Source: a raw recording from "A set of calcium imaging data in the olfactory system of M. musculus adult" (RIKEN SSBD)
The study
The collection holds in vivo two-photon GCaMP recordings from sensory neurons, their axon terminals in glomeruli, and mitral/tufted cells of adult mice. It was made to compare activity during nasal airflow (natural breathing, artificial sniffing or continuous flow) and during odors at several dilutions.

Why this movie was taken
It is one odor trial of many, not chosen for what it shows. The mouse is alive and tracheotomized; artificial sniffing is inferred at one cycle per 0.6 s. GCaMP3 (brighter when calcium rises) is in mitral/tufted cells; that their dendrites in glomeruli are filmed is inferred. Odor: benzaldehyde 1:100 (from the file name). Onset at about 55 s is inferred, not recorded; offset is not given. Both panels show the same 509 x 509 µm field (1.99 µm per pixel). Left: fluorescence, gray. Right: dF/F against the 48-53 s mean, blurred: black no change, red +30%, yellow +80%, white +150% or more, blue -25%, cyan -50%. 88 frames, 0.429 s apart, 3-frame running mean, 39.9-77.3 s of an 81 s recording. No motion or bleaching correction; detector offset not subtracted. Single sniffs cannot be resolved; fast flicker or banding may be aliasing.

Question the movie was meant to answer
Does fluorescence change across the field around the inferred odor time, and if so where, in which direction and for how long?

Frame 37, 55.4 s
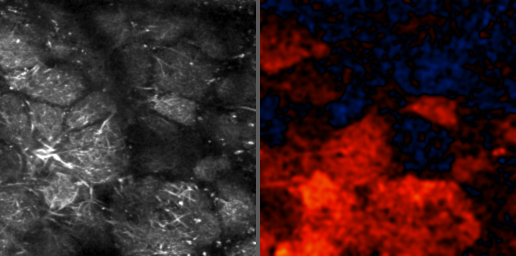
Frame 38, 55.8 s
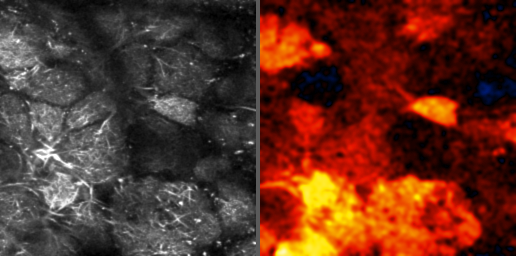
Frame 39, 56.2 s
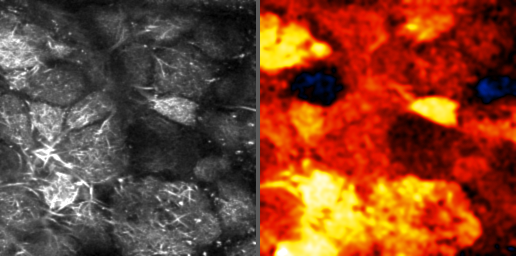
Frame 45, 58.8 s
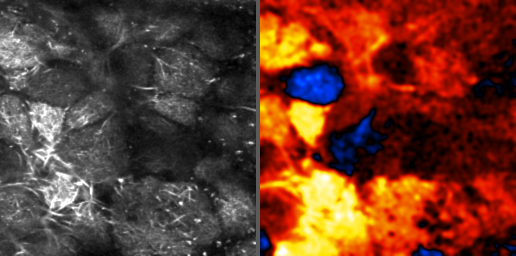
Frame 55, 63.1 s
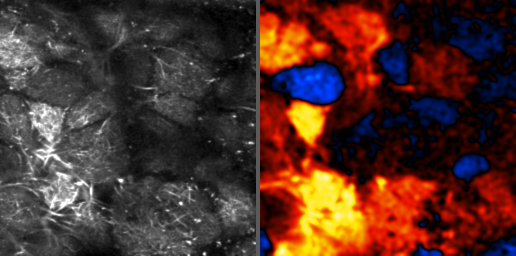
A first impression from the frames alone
A glomerulus responds at onset, fades, bursts again as other responders collapse, then turns negative. Seen: it peaks near 100% at 56.2-56.7 s and is weak by 58.8 s. It rises again from 67.4 s to about 50% at 68.3 s, falls to -10% by 69.1 s, and stays near -20%. The leading process brightens and dims with it. The notes report the second burst at the same time in two repeats. Established: some mitral and tufted cells respond to falling odor concentration. Inference: this looks like an on-off-inhibited sequence across a whole glomerular tuft, through release from inhibition, rebound, or an off response in its sensory axons. The true odor offset is not recorded.

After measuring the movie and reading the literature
Smell-map unit fires at odor's start and end
In a living mouse's smell centre one small processing unit lit up when an odor apparently arrived, went quiet while the strongest responders stayed on, flashed again for about a second as those responders began to shut off, and then fell below its resting level, the same way in 3 of 3 trials.

What cannot be tested comes first. The odor's end is not recorded, and there is no blank trial, changed duration, other dilution or recording of sensory axons. So what follows establishes a response, not its cause.

Each glomerulus of the olfactory bulb gathers sensory axons of one receptor type and hands their message to a tuft of mitral and tufted cell dendrites. Here one compact tuft brightens when benzaldehyde presumably arrives (peak 56.2 s), loses most of that by 58.8 s and lies near baseline while the strongest responders stay bright. At 67.4 s, in the frame in which the brightest responder begins to fall, it rises again, reaches about 40% of its first peak at 68.3 s, and is below baseline by 69.1 s. This happens in 3 of 3 trials of the same field: one glomerulus, and by inference one animal.

It is not noise or processing. The second burst is 0.44-0.48; the same contrast at other times never exceeds 0.083. Sniffing sampled too slowly would beat with a 1.5 s period, close to the burst's length, but its fitted amplitude is at most 0.035. The running mean only broadens events. Every pixel of the tuft takes part, the flanks change less, and the image hardly moves. The process leading in shares both bursts but not the undershoot.

How unusual is it? Of 42 segments that responded at onset, three fade and burst again in all trials; only this one also ends clearly below baseline. Undershoot by itself covers a third of the field, perhaps loss of airflow-driven activity, which is inference.

The best account is an offset response by release: suppression or saturation that grew during the odor lifts before the drive is gone. Several measurements speak against a simple version. Four of ten strongly faded segments never rebound, one with a similar onset. The steadily suppressed glomerulus does not rebound. This tuft was at baseline, not under it, before it burst. The pixelwise link between onset and rebound nearly vanishes without it. A preference for middling concentrations, reported in nearly half of mitral/tufted glomeruli, would give two bursts, but the slow first fade needs something more. A pressure step at the valve remains open.

The nearest opened paper, PMC3578271, proved offset responses in juxtaglomerular cells and counted them in 2% of glomerular regions; output neurons sensitive to decrements are also known. What is left as possibly new is the four-part sequence in one mitral/tufted tuft. The source paper could not be read and may plot it. I score it as a clean, repeatable new case of a known kind.

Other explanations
1. Concentration retrace (glomerulus prefers middling concentration, passed on the way up and down). For: PMC11908152 reports nearly half of mitral/tufted glomeruli non-monotonic, benzaldehyde among the odors. Against as sole cause: onset fades over about 2.6 s, the second burst ends within about 0.9 s. Needs other dilutions. About 0.2, overlapping the best explanation.
2. Valve or airflow step exciting mechanosensitive input at both switches. No blank to test it. Against: only 3 of 42 segments do it. Not excluded; about 0.15.
3. Faster sniffing at offset, as in awake mice (PMC3610170). Against: artificial sniffing (inferred). About 0.03.
4. Intrinsic rebound spiking after hyperpolarization. Against here: at baseline beforehand, and (56,84) does not rebound. Not against for (210,167), which was at -0.12. About 0.05.
5. Aliased sniffing: the alias period, 1.52 s, is close to the burst length. Tested: fitted amplitude 0.001-0.035 against a burst of 0.44-0.48. Under 0.02.
6. Motion, focus, display scale, spill: under 0.02.

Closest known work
Nearest: PMC3578271 (opened, passages): OFF responses in mouse juxtaglomerular neurons, proven with three odor durations; of 91 responding glomerular regions 87% ON, 11% inhibited, 2% OFF. Same: calcium rise at odor end, also in glomerular regions. Differs: synthetic dye, mainly juxtaglomerular cells, ON and OFF counted as separate classes. Left as possibly new: ON, silence, OFF and undershoot in one mitral/tufted tuft (1 glomerulus), with offset here only inferred.
PMC6397952 (opened, passages): mitral/tufted units respond to either increments or decrements of concentration. Same: output neurons, falling odor. Differs: single-unit spikes; direction-selective, whereas this tuft responds at both.
PMC11908152 (opened, passages): non-monotonic mitral/tufted glomeruli. Same: structure, benzaldehyde. Differs: no offset burst in passages read.
PMC8059884 (opened, passages): biphasic glutamate drive in 3.5% of pairs; no offset burst in passages read.
PMC3610170 (opened, passages): apparent offset responses from sniff bursts, awake.
PMC4672005, PMC8127944, PMC4585128 (opened, passages): no matching offset burst found.

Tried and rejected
Went against my first reading: (a) the rule 'what faded most rebounds most' (r=0.60) is partly arithmetic and drops to 0.18 among late-baseline pixels outside this glomerulus; withdrawn. (b) 4 of 10 strongly faded segments never rebound. (c) The area figure of 14% of the field overstates spread: by segment it is 3 of 42. (d) The process does not go negative.
Rejected artefacts: motion, repeated frames; noise; spill; sniff aliasing. Averaging: the 3-frame running mean widens events by a frame each side and lowers peaks; it cannot create a separate burst. A two-frame raw burst (f66-67) plus a step down fits best of those tried. The baseline window (48-53 s) sets the zero, so undershoot means below that window only; the movie ends before full recovery.
Failed runs: an import error, and a segmentation too coarse to find even the known glomerulus, replaced by a check. Searches 24 and 25 gave nothing closer.

